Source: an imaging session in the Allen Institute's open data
# Fifty-four inputs to one visual cortex neuron, two of them probably from the same axon

Two synapses on different stretches of one neuron's dendrites kept releasing glutamate at the same moments. They did so during films and in front of a grey screen, throughout an hour of recording. The simplest explanation is that one axon touches this cell twice.

The pair stands out because the cell's other inputs had so little in common. They preferred different orientations, followed the same grating on different beats, and sometimes quietened when a grating appeared. Read separately, 54 synapses identified the direction of a grating on 89% of trials, yet the average grating raised their summed signal by only about 6%. The cell body's rare calcium events tended to follow a brief, widespread surge of glutamate that mostly did not recur when the same stimulus was shown again.

## The cell and the experiment

An excitatory neuron in the upper layers of primary visual cortex receives thousands of synapses, from local cells, from layer 4 and from more distant sources. Each delivers glutamate when its axon fires, though not on every spike. A fluorescent glutamate sensor on the receiving cell therefore gives a view of the neurons that feed it.

This neuron lay 102 µm deep in the primary visual cortex of a four-month-old male mouse. Its depth and spiny dendrites suggest a pyramidal cell at the top of layer 2/3. It carried the fast glutamate sensor iGluSnFR4f (Aggarwal et al., 2025) and a red calcium sensor, RCaMP3, which reported activity in the cell body. A two-photon microscope followed selected dendrites in two planes 17 µm apart, at roughly 100 to 200 samples per second, for 65 minutes. The experimenters assigned all these dendrites to the one cell, though the images do not trace them back to it.

The mouse was awake on a wheel and had no task. It saw gratings drifting in eight directions at two cycles per second, 20 times each. It also saw five showings each of three natural film clips, shuffled versions of those clips, and five minutes of "zebra noise", a pattern of shifting black and white stripes.

Of 96 candidate release sites, 38 were mostly dim and hard to tell from noise. Among the rest, merging sites less than a micrometre apart left 54, called synapses here. They are a small sample that favours active inputs. Their resting signal includes some noise, so percentage changes are probably underestimates. Stimulus and imaging clocks agreed: grating responses reached half their size at about 80 ms, and zebra responses lined up across the hour to within about 20 ms.

## Two synapses behave like twins

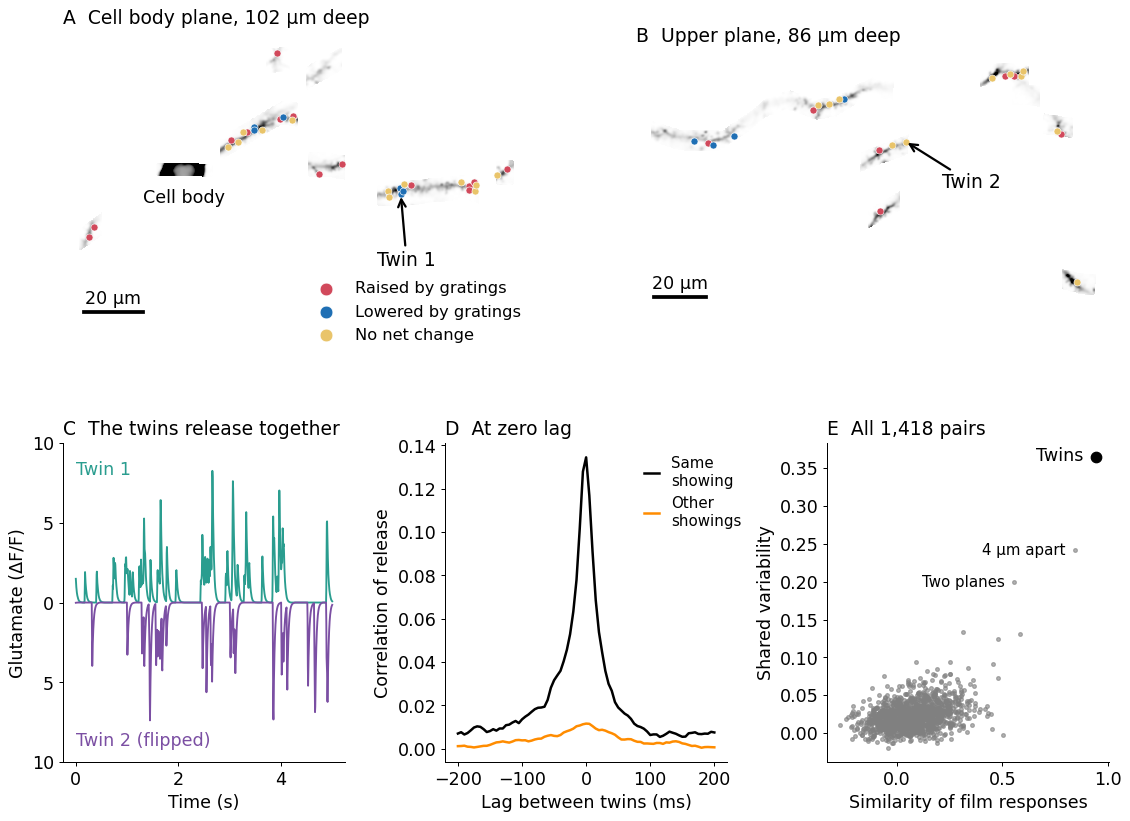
The twins lay in different planes (panels A and B). Their responses to the films were nearly identical, with a correlation of 0.95 once trial-to-trial noise is allowed for. The median among all 1,418 pairs more than 2 µm apart was 0.07. The twins also shared their departures from the average response. This shared variability was 0.36, against a median of 0.02 (panel E).

Their agreement was fast. Release at the two sites was most strongly correlated at zero lag, in a peak only 35 ms wide (panel D). The stimulus accounted for less than a tenth of that peak, which persisted when the screen was grey and when the mouse sat still, though it nearly halved over the hour as the sensor faded. When one twin gave a large release, the other released within 10 ms on about 45% of occasions, against about 10% by chance. The match was not perfect. Gratings lowered one twin by about 20% and barely changed the other, even as the two kept releasing together.

Could one synapse have been seen twice? The planes were much farther apart than the size of a spine, and neither twin's immediate neighbours shared the partner's signal to any comparable degree. Far brighter synapses had no such copy in the other plane, which argues against leakage within the microscope.

A shared axon fits these facts. Both terminals would receive the same spikes, and each would sometimes fail to release. Anatomy shows that such wiring exists. In an electron-microscope reconstruction of mouse visual cortex, about 11% of connections between layer 2/3 pyramidal cells had more than one synapse, and the two synapses of a double connection lay a median of 46.5 µm apart (Dorkenwald et al., 2022). No axon was traced here, so two tightly synchronised presynaptic cells remain possible.

Two other pairs were weaker candidates, with shared variability of 0.24 and 0.20. One pair lay 4 µm apart and the other spanned the planes. Their peaks were about 100 ms wide, which could as easily reflect separate cells with a common drive.

## Most inputs vary almost independently

Apart from these few pairs, the synapses showed no strong groups. They did share a faint common fluctuation: 95% of pairs were positively correlated. The strongest shared pattern held only 4.5% of their trial-to-trial variance, where complete independence would give about 2%. Such weak correlations add up, however, and the summed input had about twice the variance that independent synapses would produce.

Synapses with similar film responses shared somewhat more variability (rank correlation 0.32), as expected if similarly tuned presynaptic cells have inputs in common. Unreliable release and measurement noise both dilute these correlations, so the presynaptic cells are probably more alike than their synapses appear.

Sharing a piece of dendrite counted for little. The similarity of film responses averaged 0.26 for synapses within 2 µm, 0.12 at 2 to 10 µm, and 0.07 farther apart. The excess at 2 to 10 µm beat shuffled positions (p = 0.003). It was no longer significant once pairs within 3 µm and the candidate pair at 4 µm were left out (p = 0.11). Over such short distances, glutamate or light spreading between sites can mimic clustered wiring. This cell gives no firm evidence that like inputs gather along its branches.

## Inputs that agree on orientation disagree on timing

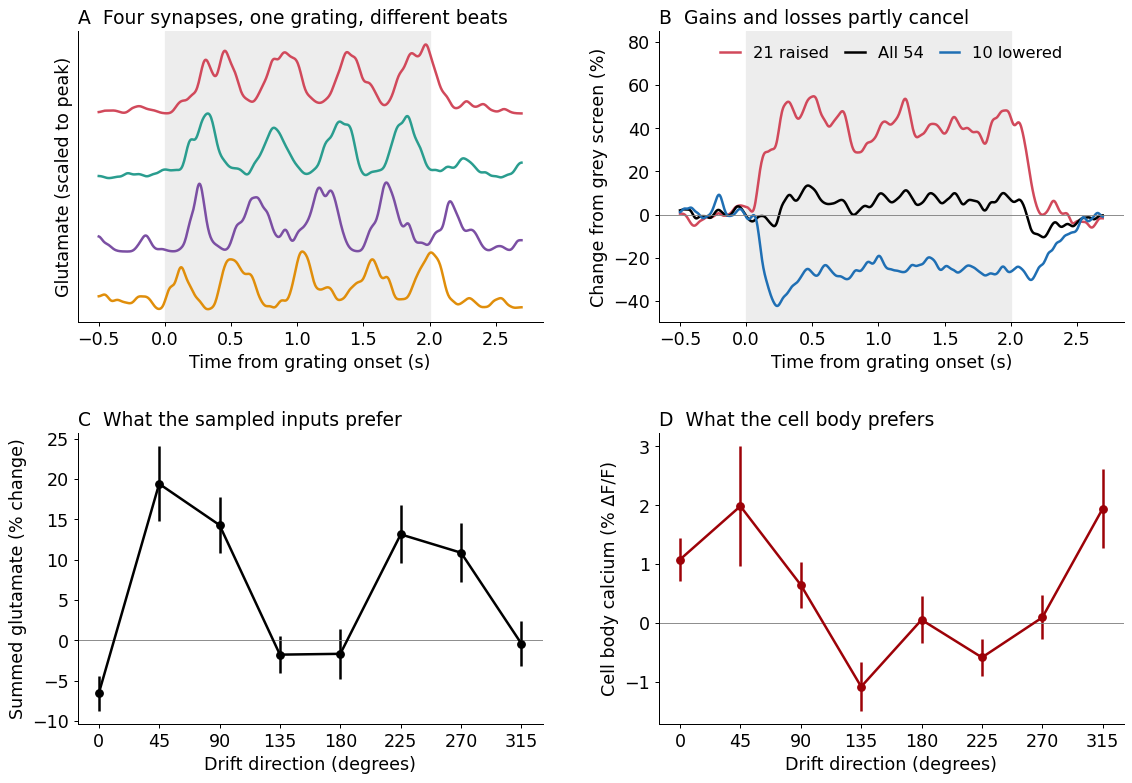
Grating direction mattered to 35 of the 54 synapses. Of these, 28 rose by at least a quarter at their best direction. On held-out trials their median rise was 71%, with 52% for the opposite direction and essentially nothing at right angles. Most cared much more about the orientation of the bars than about which way the bars moved. The most strongly driven synapse reached nearly seven times its grey-screen level.

These preferences held. Between the two halves of the session, preferred orientation moved by a median of 4°, and by less than 22.5° in 26 of the 28. All four tested orientations had their followers, with the 45° axis the most popular, at 12 synapses. A mixture of orientations on one cell is well known from calcium imaging of dendrites (Jia et al., 2010).

The fast sensor also revealed timing. Forty synapses pulsed in step with the passing bars, twice per second. In the 28 well-driven synapses, the amplitude of this rhythm was about as large as the average rise. Each kept its own beat, shifting by a median of only 37 ms of the 500 ms cycle between session halves. This resembles the behaviour of simple cells, which respond when a bar falls on a particular part of their receptive field.

The beats did not line up (panel A). The 12 synapses that preferred the 45° axis peaked at scattered times through the cycle. Their combined rhythm was 36% of what perfect alignment would give, and random timing would give 32%. The six that preferred the 90° axis were no better aligned.

The presynaptic cells probably have receptive fields at different positions or with different layouts of light and dark regions. Pooling them turns several rhythmic signals into a steadier one. This is the classic proposal for building a complex cell, which responds to an orientation wherever the bars fall. The cell body responded too weakly to show whether it is such a cell.

## Gratings withdraw some excitation as they add more

Averaged over directions, gratings raised the signal at 21 synapses and lowered it at 10 (panel B). The lowered synapses lost a median of 24% of their grey-screen signal, and the most affected lost 64%. The fall was half complete by 90 ms, almost as soon as the rise elsewhere, and lasted throughout the two-second grating.

Movement did not explain it, since all ten fell on trials when the mouse was still. It was also repeatable. Nine synapses picked out as suppressed in the first half of the session all fell again in the second. These were not poor visual inputs: they followed zebra noise about as faithfully as the raised synapses did.

The gains and losses partly cancelled. The raised synapses added 15% to the summed grey-screen signal, the ten lowered ones removed about 6%, and the remainder removed another 3%. The net rise was 6 ± 2% (mean and standard error), reaching 19% at the best direction. Much of what a grating did to this cell was to change which of its inputs were active.

The sensor measures glutamate, so the fall reflects less excitation arriving from other cells. Those cells may be inhibited by a grating that fills the screen. Neurons suppressed by gratings of every direction are known in mouse visual cortex, but calcium imaging finds them mainly among inhibitory cells and only rarely among excitatory ones (Millman et al., 2020). The source of these inputs is unknown.

## Zebra noise drives the inputs more faithfully than natural film

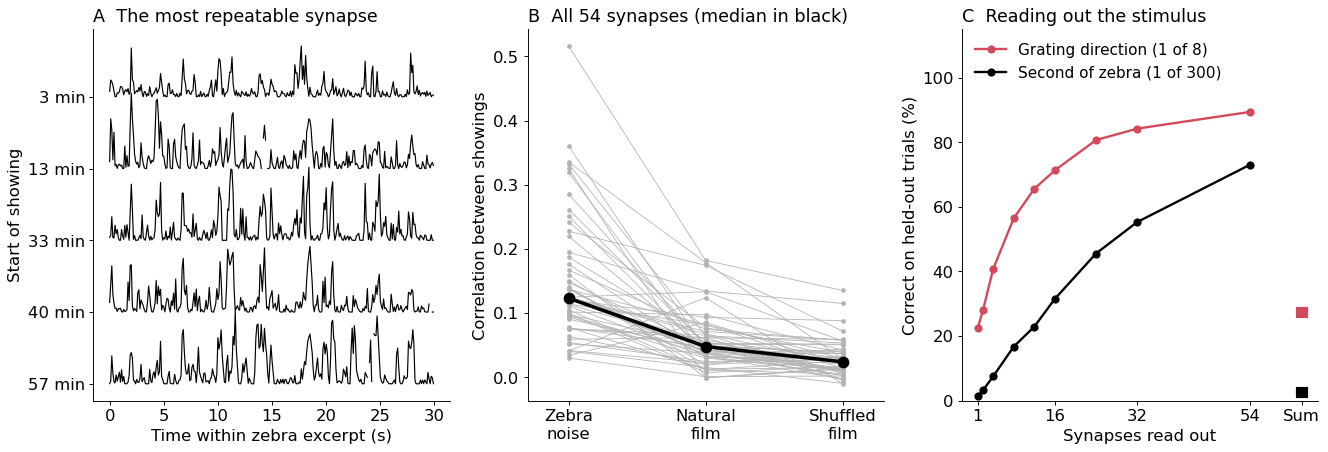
All 54 synapses repeated their response to zebra noise better than chance, compared with 47 for natural film and 33 for shuffled film. The median correlation between two showings, measured in 100 ms steps, was 0.12 for zebra noise, 0.05 for natural film and 0.02 for shuffled film. The best synapse reached 0.52. Zebra noise beat natural film at 50 of the 54 synapses, and natural film beat its shuffled version at 43. The order was unchanged when durations were matched or running was excluded.

The amount of input differed less than its timing. Summed glutamate was 16% above the grey-screen level during zebra noise, 6% above during natural film, and at that level during shuffled film. A likely reason for the order is that zebra noise keeps sweeping strong edges across every receptive field, whereas natural scenes do so only occasionally. The shuffled films, presumably the same frames reordered, may change too quickly for these inputs to follow. Contrast and speed were not separated from naturalness, so neither idea is tested.

Although each synapse was noisy, a few dozen described the stimulus well. On held-out trials, one randomly chosen synapse identified the grating direction 23% of the time, where chance is 12.5%. Eight synapses reached about 57%, 24 reached 81%, and all 54 reached 89%. Timing helped, since average levels alone gave 79%. A readout learned in one half of the session scored 90% in the other.

The same 54 synapses identified which of the 300 seconds of zebra noise was playing on 73% of attempts, and accuracy was still climbing with each synapse added. Their sum managed only about 3% on this test, and 28% for grating direction. Pooling did average away noise, as the sum repeated better across zebra showings (0.27) than a typical synapse. What it lost was the pattern across inputs that tells one stimulus from another.

## The cell body tends to follow brief surges of input

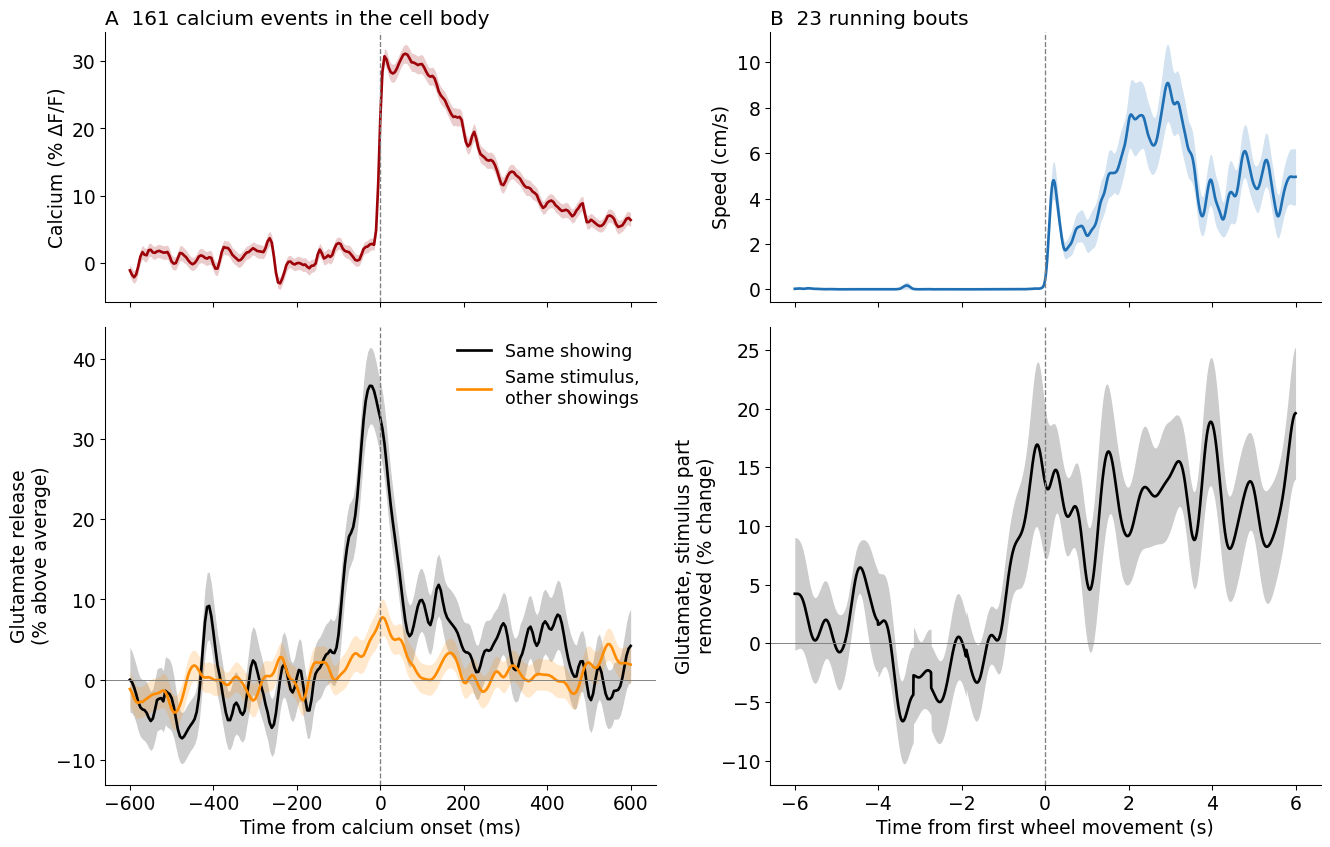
The cell body produced 161 clear calcium events, about 2.5 per minute. Only three downward deflections passed the same threshold, so few events can be noise. They probably mark bursts or the more visible spikes, and many single spikes may have been missed, especially as the red sensor faded by more than half during the session.

On average, glutamate release began to climb about 100 ms before an event. It peaked 37% above average roughly 25 ms before the calcium rose, in a surge about 100 ms wide (panel A). Over the tenth of a second before onset, release was 21 ± 3% above average, compared with 2% at random nearby times. The surge appeared in both planes and was much the same in the 108 events free of wheel movement and lost frames. Its lead makes leakage of the calcium signal an unlikely cause. The dim, discarded sites also rose, by 15%, so part of it may be diffuse glutamate or a shared optical change.

The surge was broad but uneven. Averaged over events, 46 of the 54 synapses were raised. The ten that rose most before half of the events rose about 40% before the rest, against 15% for the other synapses. Both twins rose more than most, by about 45% and 75%. The pattern across synapses repeated with a correlation of about 0.4, but only about 0.2 in events free of wheel movement and lost frames, so some of it may reflect movement or arousal.

The stimulus explained only a small part of the surge. At the same points in other showings of the same stimulus, release over that tenth of a second was about 3% above average and peaked at 8%, a fifth of the full surge. A plausible account is that the cell fires when a passing wave of network activity lifts many inputs together. Eye movements, which could change the retinal image between showings, might also contribute.

From one event to the next, the link was loose. The sampled input was in the top tenth of its values before only about a quarter of events. And only 21 of the 582 largest surges were followed by a detected event, though that is two to three times chance.

The cell body was nonetheless weakly visual, and the sampled inputs did not predict its preferences. Thirteen of its 17 events during gratings came at 45° or 315°, and its calcium signal depended on direction (p < 0.001). The summed input favoured 45° too, but did not rise at 315°, and the two tuning curves correlated at only 0.14 (grating figure, panels C and D). The cell body also repeated its response to natural film at least as well as to zebra noise, unlike its inputs.

Sampling may explain these mismatches, since just three synapses supplied half of the summed orientation bias. Unseen synapses, inhibition and differences in synaptic strength could each shift the output. The cell body's own tuning is also uncertain, agreeing only moderately between session halves (0.48).

## A third of the inputs rise with running

The mouse ran for only 6.5% of the session. With the average stimulus response removed, running raised the signal at 17 synapses, by 11 to 65%, and lowered it at one. The average over all 54 was a rise of 8%, comparable to the net effect of a grating. A synapse's running effect was moderately consistent between session halves (0.52) and unrelated to whether gratings raised or lowered it. The dim sites changed by only 1%, which argues against a general movement artefact.

The rise seemed to begin before the first step (panel B). In the last second before the wheel turned, input was already up by 12 ± 5%, and it rose in 18 of 23 bouts (p = 0.02). The cell body's calcium events were not reliably more frequent during running, at about 3 per minute against 2.4.

Locomotion is known to strengthen responses in both visual thalamus and visual cortex (Aydın et al., 2018), so these synapses may simply pass on that change. An early start would fit arousal or preparation to move better than feedback from the legs. Without pupil or posture measurements, that remains a guess.

## What this cell suggests

In this one neuron, most of the sampled excitatory inputs were individually selective, stable over an hour and only weakly correlated. Differences in their preferred orientation, timing and sign kept their total fairly level as stimuli changed. The cell's visible output became more likely in the brief moments when that total rose. A double contact like the twins would give one presynaptic cell a second chance to be heard whenever release fails at the first. Both twins were unusually active just before the cell's calcium events, but one pair cannot show whether double contacts have any special hold on firing.

